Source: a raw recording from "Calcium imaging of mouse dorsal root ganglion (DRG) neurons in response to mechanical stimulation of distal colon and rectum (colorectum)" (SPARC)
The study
The authors remove mouse colorectum with its spinal nerves and T12 to S1 DRGs still attached, keep them in warm Krebs solution, stimulate the colorectum mechanically and then chemically, and image whole ganglia to characterise colorectal afferents and find where they lie.

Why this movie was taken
It is one of many recordings collected across ganglia, mice and stimuli, not chosen for what it shows. It films the L6 DRG of a female mouse, 29.7 weeks, saline group (not explained). The file name suggests graded colorectal distension, 15 to 60 mmHg; onset times are not recorded. "Lyr3" is probably a focal layer; Lyr1 and Lyr2 files exist. VGLUT2 neurons express GCaMP6f (brighter when calcium rises); only a small share of a ganglion's neurons serve the colon. Widefield, 175 frames over about 35 s (estimated), one frame kept in 12, so brief events can be missed; scale unknown. Top: fluorescence as deposited, reduced in size. Bottom: same field aligned, each spot's rise over baseline relative to its surroundings (black none, white 4%), lightly smoothed; it hides field-wide changes, and movement, focus shifts or debris can light it up. Rings or crescents during shifts are probably dust.

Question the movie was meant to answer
Do any neurons in this ganglion change their calcium signal during the probable distension, and if so, where and when?

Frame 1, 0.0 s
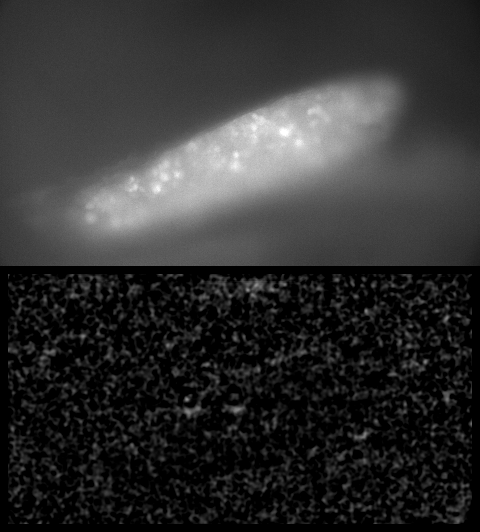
This L6 ganglion holds the cell bodies of sensory neurons, each with one axon that splits into a branch to the periphery and a branch to the spinal cord. A minority of these neurons supply the colorectum. When distension stretches the gut wall, mechanically gated channels in their endings depolarise the terminal, and spikes travel up the still-attached nerve. Spikes that invade the soma open voltage-gated calcium channels there, and GCaMP6f in the VGLUT2 neurons should brighten in step with firing. Afferents with low thresholds would be expected to respond early in a graded stretch, and high-threshold ones, often nociceptors, only at higher pressures.

For now the ganglion appears to be at rest, although the stimulus timing is unknown. Several dozen somata stand out singly and in small clusters, mostly toward one long edge, over a haze of out-of-focus neurons. Their steady brightness cannot be read as firing: it could reflect more GCaMP6f, higher resting calcium, poor cell health or simply better focus. The relative-change map shows mainly noise, and its few faint crescents look more like dust or slight movement than round cell bodies. No neuron is convincingly active yet, so the test is whether a soma-sized spot rises and then decays in place.

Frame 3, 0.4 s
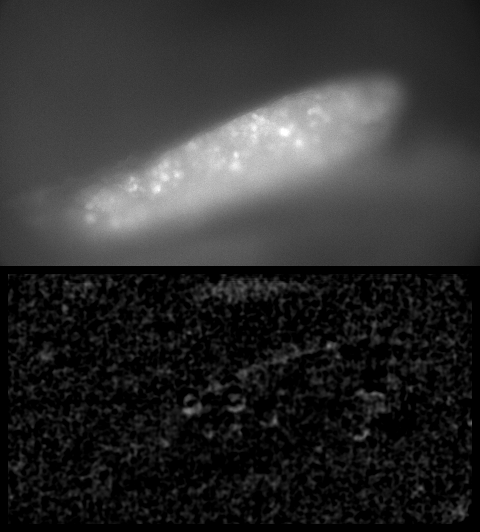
The ganglion's neurons still show no convincing response, and the ganglion itself stays still. Over 0.4 s the relative-change map picks out a thin line along the long upper margin and fills the crescents into rings, but the somata keep both their brightness pattern and their position to within a few hundredths of a soma diameter. These marks therefore do not show a fresh movement; they would also appear if the tissue's present position merely differs from the one that sets the baseline.

An irregular patch has appeared near the margin at the ganglion's blunt end. It lacks the outline of a single soma and lies beside a darkened area, so local movement or debris explains it better than firing. Bath flow or a loose piece of tissue could cause it while the rest of the ganglion holds its place, so it does not date the distension. GCaMP6f can brighten within a few hundred milliseconds during strong firing, so the lack of a soma-shaped rise argues against a strong response in the focused cells so far; weak or deep responses could be missed.

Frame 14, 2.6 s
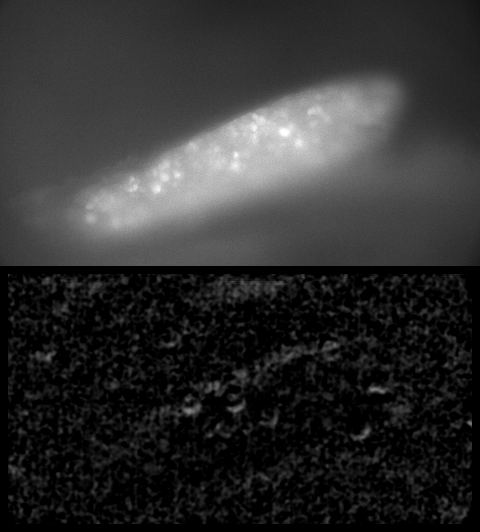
One mid-ganglion neuron may just have fired a spike or two. A tiny, soma-sized rise of about 1.5% appears at 2.6 s, some four times the frame-to-frame noise, where there was none at 2.4 s. It lies beside a faint crescent and has been seen only once, so it is a candidate, not a response. The other focused neurons stay quiet, and the ganglion has not left its starting position, so whole-tissue displacement does not explain the rise.

The irregular patch at the blunt end persists to 0.8 s, fades by 1.2 s and is gone by 1.6 s; a thin bar then appears close by. GCaMP6f could fall that quickly after a brief burst, but neither shape fits a round soma, so passing debris or local movement remains more likely.

In a similar mouse preparation, L6 held about 90% of the colorectal afferents found, and about half of them responded to low-pressure distension (PMC6513768). The general quiet here would fit a stimulus that has not yet begun, but also a focal layer with few colorectal cells, or responses too weak to detect.

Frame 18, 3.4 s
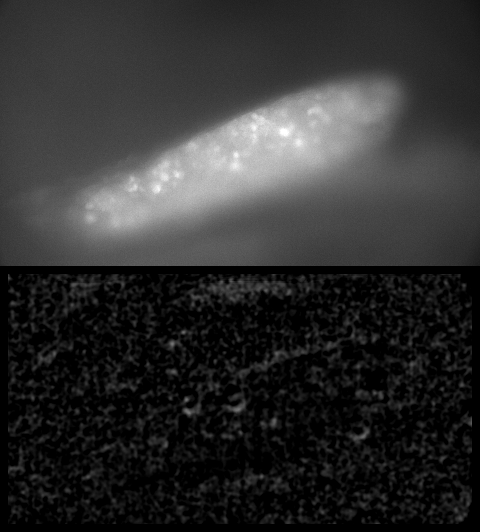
The mid-ganglion neuron's faint signal, if real, is already over: the rise seen at 2.6 s shrinks to less than half by 3.2 s and is lost by 3.4 s. A small step up followed by a decay over most of a second is what one or a few spikes should leave in GCaMP6f. Nothing else in the ganglion marks a stimulus at that time, so this could be spontaneous firing, and at about 1.5% it needs a repeat at the same place before it can be trusted.

The ganglion still holds its starting position. The streak along its upper margin thins and the bar near the blunt end fades to fragments, but the somata do not move, so the blunt-end changes are local rather than the whole tissue easing back.

One small, faint spot within the ganglion becomes more compact from 3.0 s. It develops where a crescent already lay and barely exceeds the noise, so it is more likely an artefact than a neuron starting to fire. The other crescents persist with little change, which fits dust better than calcium transients. If distension has begun, it has not yet driven a clear response in this layer.

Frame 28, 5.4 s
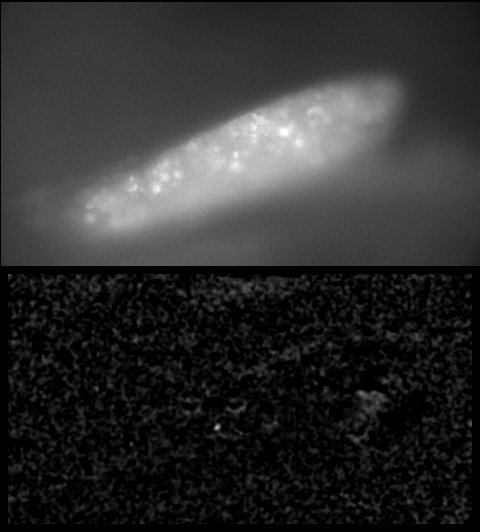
One neuron is probably beginning to respond, just after the whole ganglion has moved. The ganglion shifts at 4.8 s, by about a fifth of a soma diameter at first, and holds the new position. Within about half a second a small, compact rise appears among the mid-ganglion somata: faint at 5.2 s, clear at 5.4 s and absent at 5.0 s. It sits exactly where the faint rise of 2.6 s lay, which favours a neuron over a passing speck. If spikes are driving calcium entry, it should stay in place, outlast the next few frames and decay smoothly.

A sudden shift that is held could come from the gut being stretched and pulling on the attached nerve, which would make this the start of distension. That is a guess, because bath flow or handling could also move the tissue, and the shift itself could alter how brightly a soma shows.

The irregular patch at the blunt end returns by 3.8 s, is strong at 4.0 s, fades by 4.8 s and reappears at 5.4 s. Recurrence at one site argues against debris simply drifting past, and probably reflects repeated local movement. The patch was strong before the ganglion shifted, so the two movements are separate.

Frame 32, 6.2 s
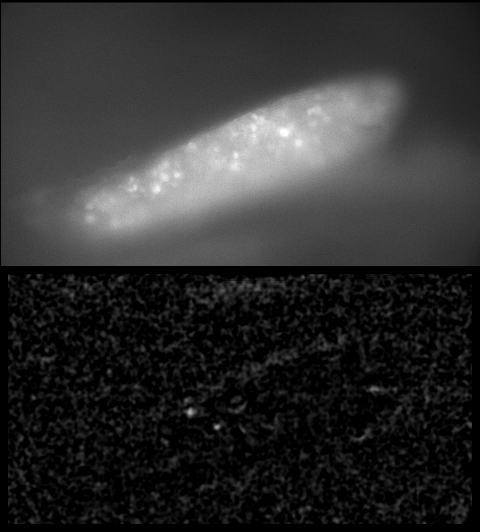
A second neuron may now be joining the first. The mid-ganglion spot holds its place and compact shape through 6.2 s, making drifting debris unlikely and fitting a small, sustained calcium rise of about 2%. From 5.8 to 6.0 s a stronger spot appears nearby, on a soma at the upper margin, and stays through 6.2 s. If both are real, two sensory neurons are firing while most of their neighbours stay quiet, as expected when only a few cells serve the colorectum.

The ganglion moves little over these frames: it stays in the shifted position reached soon after 4.8 s and creeps only slightly further. Both rises therefore develop while the tissue is held, which suits a response to maintained stretch better than a jump in position. The second spot still needs caution, because it forms where a faint crescent and then a short bar lay, and a small drift of that soma past dust could add to its brightness. A rise well above the starting level, followed by a decay while the tissue stays put, would favour firing.

The blunt-end patch peaks at 5.6 s, then gives way to a bar by 6.0 s, repeating its earlier sequence. That favours recurrent local movement over bursting deep neurons.

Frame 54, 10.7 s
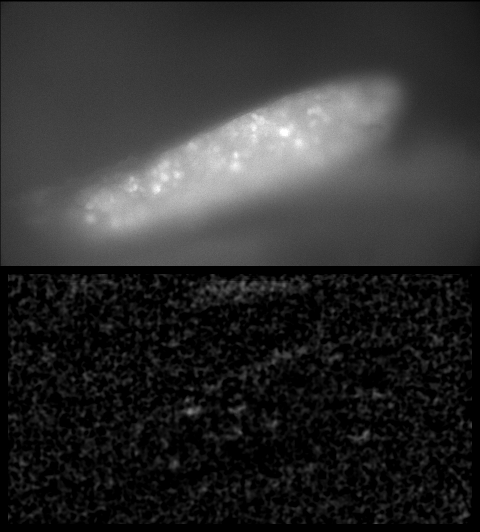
Two neurons have fired and largely recovered. The upper-margin soma's GCaMP6f signal strengthens by 7.0 s, stays high through 8.4 s, dips at about 9.1 s, partly returns at 9.5 to 9.9 s and falls to a faint smear by 10.7 s. A rise lasting over two seconds probably reflects repeated spikes admitting calcium, then pumps and buffering clearing it as firing slowed. The partial return starts before the ganglion moves and could be more spikes, although the blunt-end bar recurs then.

The mid-ganglion cell peaks near 7.2 s at almost 4% and declines to baseline by 8.4 s. The ganglion stays in its shifted position until 9.5 s, so this fall is not a return of the tissue; it looks like calcium clearance, with firing slowing under a maintained stretch, as adaptation would produce.

From 9.7 s the ganglion moves back about halfway toward its start. The shifted position was thus held for just under 5 s, the step length used for colorectal distension in a similar preparation (PMC6513768), so it probably marks the first distension. A faint, broader spot lower in the ganglion grows from about 7.0 s and persists, and may be an out-of-focus third cell.

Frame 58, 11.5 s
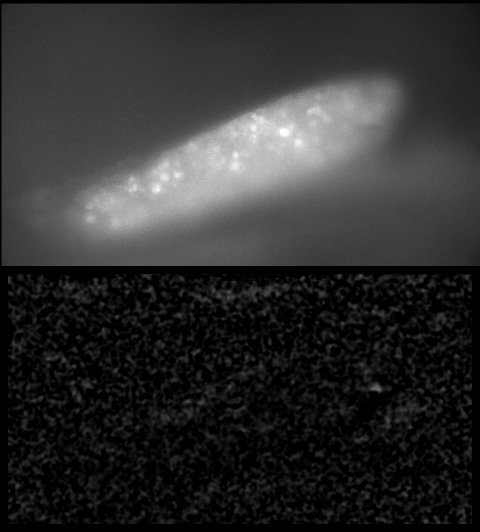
The neurons are quiet in what looks like a pause between two stretches. The upper-margin soma's residual rise spreads into a smear from 11.1 s and is lost in the noise by 11.5 s, as expected once firing stops and calcium is pumped out or sequestered. The possible third cell, lower in the ganglion, fades over the same interval, and the mid-ganglion cell stays at baseline. Until 11.1 s the ganglion rests in its partly returned position, so quiet afferents would fit relaxed gut.

At 11.3 s the ganglion shifts again, and by 11.5 s it lies beyond the furthest point of the first shift. The crescents vanish with this step, so the last of the upper-margin signal could have been cut short by displacement. If the shifts mark distensions, a second has just begun, about 6.5 s after the first, and neurons should brighten within the next half second or so.

At the blunt end, the bar dims by 11.3 s and a compact bright spot appears there at 11.5 s beside a dark wedge. A neuron could brighten this fast, but the paired dark area and the site's history favour another local movement.

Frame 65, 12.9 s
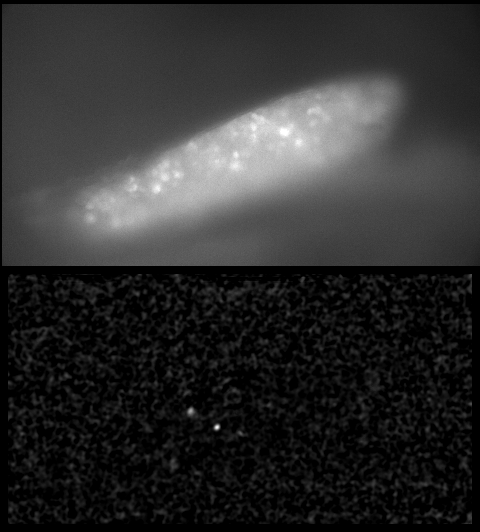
The same two neurons fire again, now that the ganglion has shifted further and is holding its new position. The upper-margin soma is visible at 11.7 to 11.9 s, strongest around 12.1 to 12.5 s and slightly weaker by 12.9 s. The mid-ganglion soma gives a small rise of about 1.5% at 11.7 to 11.9 s, drops back, then climbs strongly from 12.5 s to over 3% by 12.9 s. Both rises are compact, stay in place and match cell bodies in the fluorescence. They persist or grow as the blunt-end patch vanishes and while the tissue hardly moves, so calcium entry explains them better than displacement.

Both cells start within about half a second of the 11.3 s shift, much as the mid-ganglion cell did after the shift at 4.8 s. That timing would fit stretch-evoked firing, with each shift marking a step of distension. The upper-margin cell reaches its first peak sooner, but the onsets are too close to rank. Their different courses suggest that each neuron follows its own drive or threshold.

The faint, broad spot lower in the ganglion also returns from 11.9 s, strengthening the case for an out-of-focus third cell.

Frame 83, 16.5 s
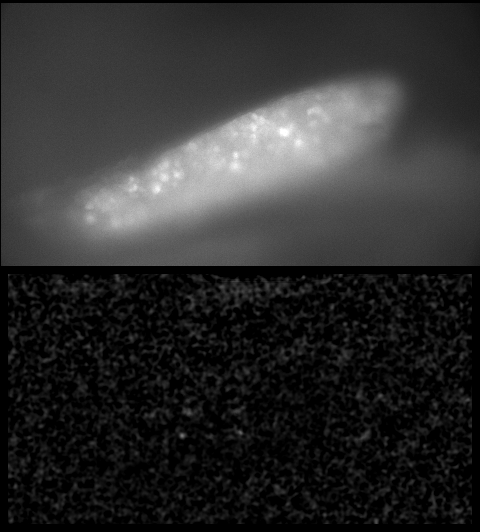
Both neurons complete a second episode, and both recover before the ganglion moves back. The mid-ganglion soma does not fade steadily: its signal peaks at 12.9 s, dips at 13.3 s, rises again at 13.7 s and is strongest at 14.3 s, at about 4%. It then falls smoothly in place and is lost by about 15.3 s. Those separate peaks fit repeated bursts, and the last decline, over about a second, is what a calcium transient should show as firing stops and pumps and mitochondria clear the load.

The upper-margin neuron peaks at 13.3 to 13.5 s, stays high at 14.1 s, drops by 14.7 s, partly returns at 15.3 s and is gone by 15.9 s. Its easing at 12.9 s was therefore a dip, and it probably fires in separate bursts too. The 15.3 s return is less secure, because the blunt-end bar and dark wedge reappear then.

The ganglion holds its shifted position until 16.1 s and eases back at 16.3 s, about 5 s after it moved. Both somata fell silent before that, so release of the tissue did not end their signals; adaptation to a held stretch could. The possible third cell fades from about 13.5 s. At 16.3 to 16.5 s a small speck becomes visible near another soma.

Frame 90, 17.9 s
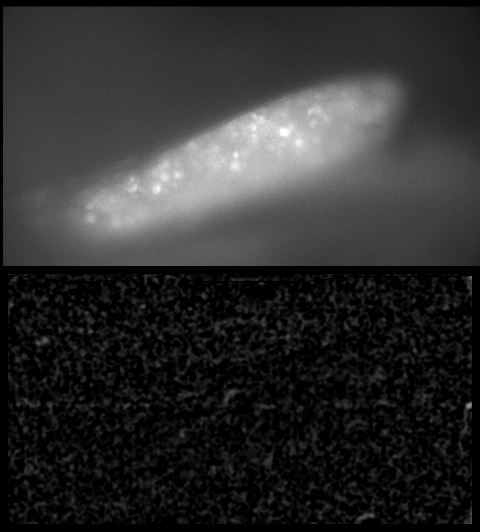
A further neuron may have given one small signal while the two responsive cells stayed quiet. The speck beside another soma grows to a compact rise of a little over 2% at 16.3 to 16.9 s and then shrinks through 17.7 s to under 1% at 17.9 s. Its rise and fall in one place would fit a brief calcium transient. However, it spans the time when the ganglion sits partly returned from its last shift, and it borders a bright cell body, so a small offset of that neighbour could mimic it. It remains only a candidate.

The ganglion makes its largest move so far at 17.9 s, to nearly one soma diameter from its starting place, and thin crescents appear inside and outside it, as fixed dust would produce. The patches and arc near the blunt end at 17.3 to 17.5 s fade by 17.7 s and are probably local movement.

This is the third such shift, at intervals of about 6.5 s, and each has gone further than the one before. A rising series of gut distensions pulling on the nerve would do this. If so, the mid-ganglion neuron should brighten again shortly.

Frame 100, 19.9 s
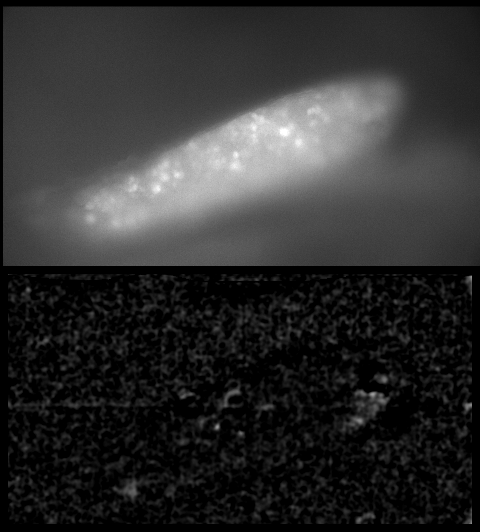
A third episode is probably under way in the mid-ganglion neuron. Its soma brightens by nearly 3% at 18.7 s, 0.8 s after the ganglion shifted, decays by 19.5 s and brightens again by 19.9 s. Two separate rises, each fast and compact, would fit short bursts of a few spikes rather than steady discharge. The ganglion has held its position since 17.9 s, so neither rise tracks a whole-tissue movement. A second spot that stands out at 19.9 s hugs the edge of a bright soma and is weak, so it may be slight local movement.

A broad, soft glow toward the narrow end grows from about 19.3 s. It lies well away from the faint spot seen earlier lower in the ganglion, so if it is a neuron it is a different one, out of focus. Its slow growth while the tissue is held favours calcium over displacement.

The blunt-end patch, small at 18.9 to 19.3 s and gone by 19.5 s, returns large at 19.9 s beside its dark wedge, so local movement cannot be excluded for the signals seen just then. Activity has now followed each of three shifts, at 4.8, 11.3 and 17.9 s, which fits stepped distension better than chance.

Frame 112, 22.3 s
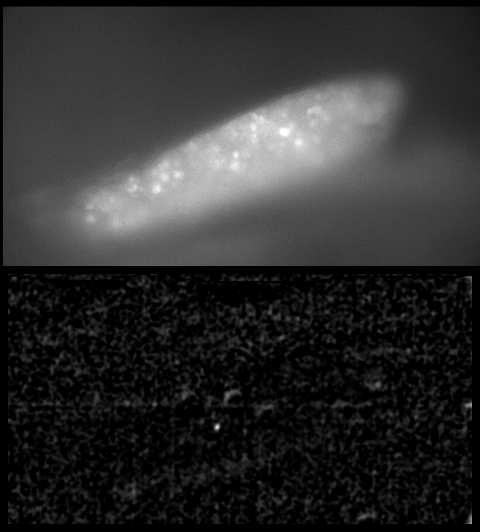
The mid-ganglion neuron is now probably firing, and it passes the test set earlier: its rise grows after the blunt-end movement has gone. The spot is nearly lost at 20.3 to 20.7 s, jumps by 21.1 s once the patch has vanished, and stays compact and in place through 22.3 s, becoming slightly smaller at the end. A fast rise held for over a second, to about 4%, fits repeated spikes bringing in calcium faster than pumps and buffers can clear it. The ganglion keeps the same position throughout, so displacement explains it poorly.

The neighbouring spot flickers weakly until 21.9 s and is lost by 22.3 s, so it remains doubtful. The broad glow near the narrow end is strongest at 20.3 to 21.1 s, then fades by about half while the spot persists. It outlasts the patch and fades with the tissue held, which favours a calcium transient in an out-of-focus cell.

The upper-margin neuron shows no rise this time. In this position a dust shadow darkens its site and the map cuts off anything below baseline, but the fluorescence itself is steady there, so a transient like its earlier ones would probably have shown. These cells do not seem to fire as a fixed group.

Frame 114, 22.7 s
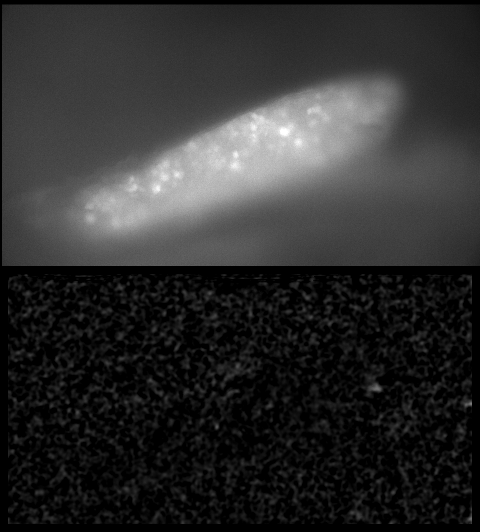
The mid-ganglion neuron's signal collapses, and most of that fall looks like calcium clearance. Its rise drops from about 4% at 22.1 s to 1.5% at 22.5 s while the ganglion still holds its position and the crescents are nearly unchanged, as expected if firing has slowed and calcium is being pumped out or sequestered. By 22.7 s, when the ganglion moves back and the crescents vanish, only about 1% is left, so displacement can have removed little. The drop takes about 0.4 s, faster than the recovery of about a second after 14.3 s, as a smaller load would allow.

The faint glow near the narrow end had already lost about half its strength by 21.7 s with the tissue held. What remained disappears with the shift, so its end is less secure than its decline.

The ganglion has now held a shifted position for just under 5 s for the third time, as three equal steps of distension would produce. The blunt-end patch becomes more compact by 22.5 s and remains at 22.7 s; given its history, local movement remains likelier than firing. No focused soma is now clearly active.

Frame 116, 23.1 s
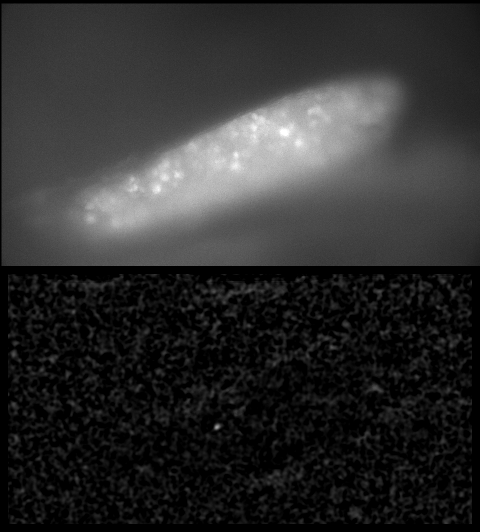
The same mid-ganglion neuron appears to fire again, just after the ganglion has moved back. At the site of the trace left at 22.7 s, the signal is slight at 22.9 s and clear by 23.1 s, at close to 3%, compact and in exactly the place of its earlier rises. So quick a rise fits a short burst of spikes, with calcium entering through voltage-gated channels faster than it can be cleared.

Displacement explains it poorly: the crescents and margin streak stay absent, the ganglion has almost stopped moving by 22.9 s, and the blunt-end patch fades while the neuron brightens.

This burst differs from the others in its timing. If the shifts mark distension, it comes during the pause, about half a second after release. An afferent could fire as the gut wall recoils or contracts after stretch, or the burst could be spontaneous, like the faint rise near 2.6 s before any shift. It therefore warns against tying every spike in this cell to the held stretch. No other focused soma joins in, so this looks like one cell's own drive.

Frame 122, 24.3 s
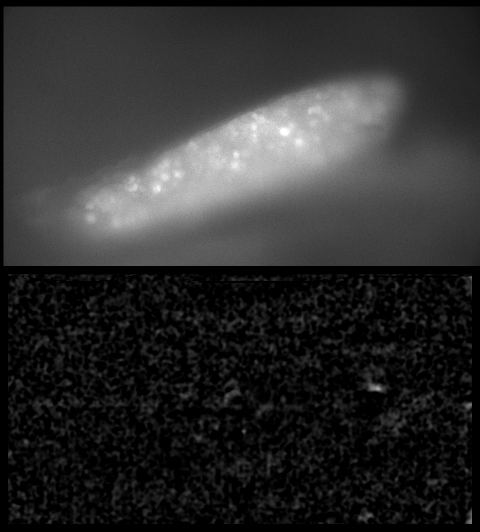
The mid-ganglion neuron completes a brief signal, and its recovery comes before the next movement of the ganglion. The rise holds at 23.3 s, weakens by 23.5 s, is only a trace at 23.7 s and is close to baseline by 24.1 s, staying compact and in place. This fits a short burst: spikes stop, calcium entry falls, and pumps and buffers bring the small load down over somewhat less than a second, much like the recovery after 14.3 s. A faint band along the upper margin at 23.3 to 23.7 s means slight drift could hasten the apparent loss.

The ganglion shifts again at 24.3 s, about 6.4 s after the previous outward move, and faint crescents reappear. On the pattern so far, this would be a fourth stretch, and the mid-ganglion neuron should brighten within a second. The blunt-end bar returns at 24.1 s, just before the shift, and strengthens by 24.3 s beside its dark wedge, again a local movement.

No focused soma is clearly active now. The afferents in this layer have tended to signal during the held positions and fall quiet between them, with this last short burst as an exception.

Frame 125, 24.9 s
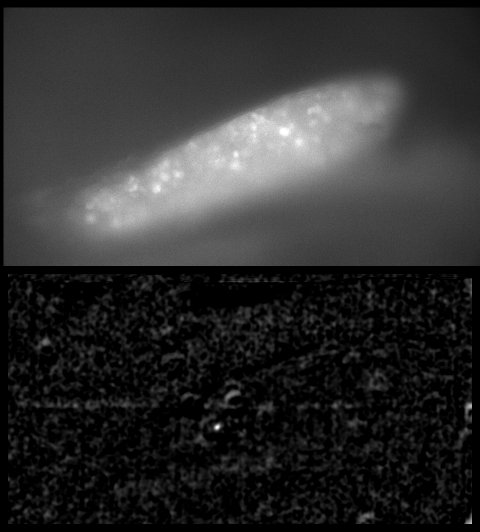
The mid-ganglion neuron starts another burst, about half a second after the ganglion's fourth outward shift. Its soma is at baseline at 24.5 s, faint at 24.7 s and bright by 24.9 s, when its rise is close to 4%. That speed would fit spikes opening voltage-gated calcium channels in the soma. The spot lies in the same place as at 23.1 s and in the earlier episodes, so this is almost certainly the same cell. A weaker speck nearby fades by 24.9 s and is no evidence of a second response.

Movement is a weaker alternative than it might seem. The ganglion jumps at 24.3 s and has reached its new position by 24.5 s; the soma is still dark then and brightens only afterwards, with the tissue held. The spot does lie beside a faint ring and the margin streak is reappearing, so some caution remains. Persistence with a smooth decay would favour calcium.

The ganglion now lies about one soma diameter from its starting place, its furthest yet. If the shifts mark graded distension, this is the strongest stretch so far, and the neuron's response should be at least as large as before.

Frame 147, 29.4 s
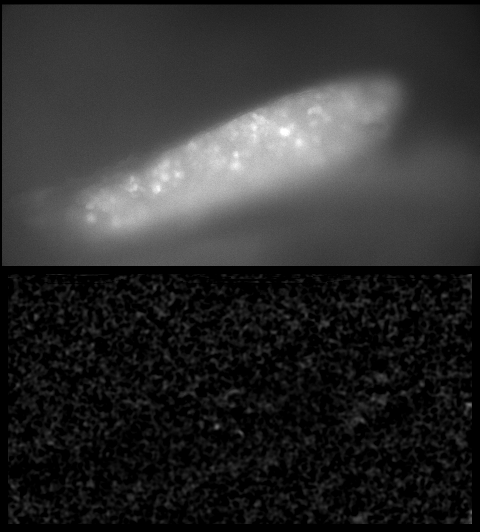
The mid-ganglion neuron fires for several seconds, its longest and largest signal so far. Its rise reaches about 6% at 25.1 s, eases, climbs to some 7% at 27.0 s and stays high, compact and in place to about 28.4 s, nearly twice the peaks of the earlier episodes. Such a plateau would fit continuing spikes, with calcium entry through voltage-gated channels roughly matching clearance by pumps and buffers. The ganglion holds its position, with only a slight creep, and the faint blunt-end patch comes and goes without altering the rise.

The signal then decays in place. From 28.4 s it falls step by step, to about 2% by 29.2 s, while the ganglion is still held. The ganglion moves back only at 29.4 s, when a trace remains, so the decay belongs mostly to the cell. The neuron thus passes both the persistence and the decay tests.

This is the fourth shifted position held for about 5 s, each further than the last. A low-threshold colorectal afferent responding at every step of a graded distension, and most at the highest, would behave like this, although one series cannot separate higher pressure from better focus. No other focused soma responds convincingly.

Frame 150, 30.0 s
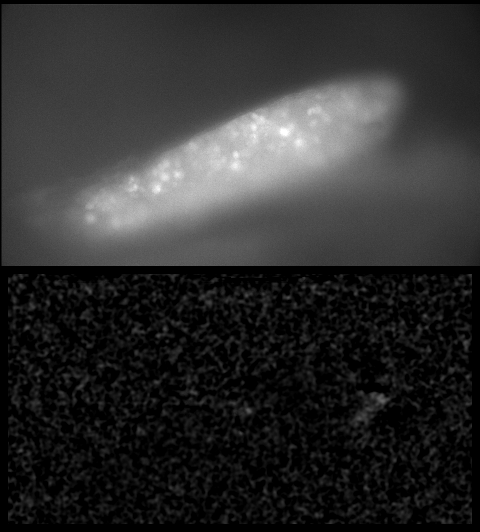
The mid-ganglion neuron has probably stopped firing, and its last calcium is now below detection. The trace left at 29.4 s stays in place, is weaker by 29.6 s and is gone by 29.8 to 30.0 s. It continues the decline that began before the ganglion moved back, and the two parts join smoothly, as pumps and buffers clearing one calcium load would make them. The nearby crescent remnant fades over the same frames, so settling tissue may account for a little of the tail.

The ganglion comes to rest by 29.8 s about half a soma diameter from where it began, not fully back. The attached nerve or tissue may have crept under the repeated pulls.

A different small spot closer to the upper margin becomes clearer at 30.0 s, having barely exceeded the noise at 29.4 and 29.8 s. It could be another soma starting to fire, but it is weak. It also brightens just as the blunt-end patch regathers and strengthens beside its dark wedge, probably another local movement. If this is calcium entry, the spot should grow or hold once that patch fades. No focused neuron is convincingly active now.

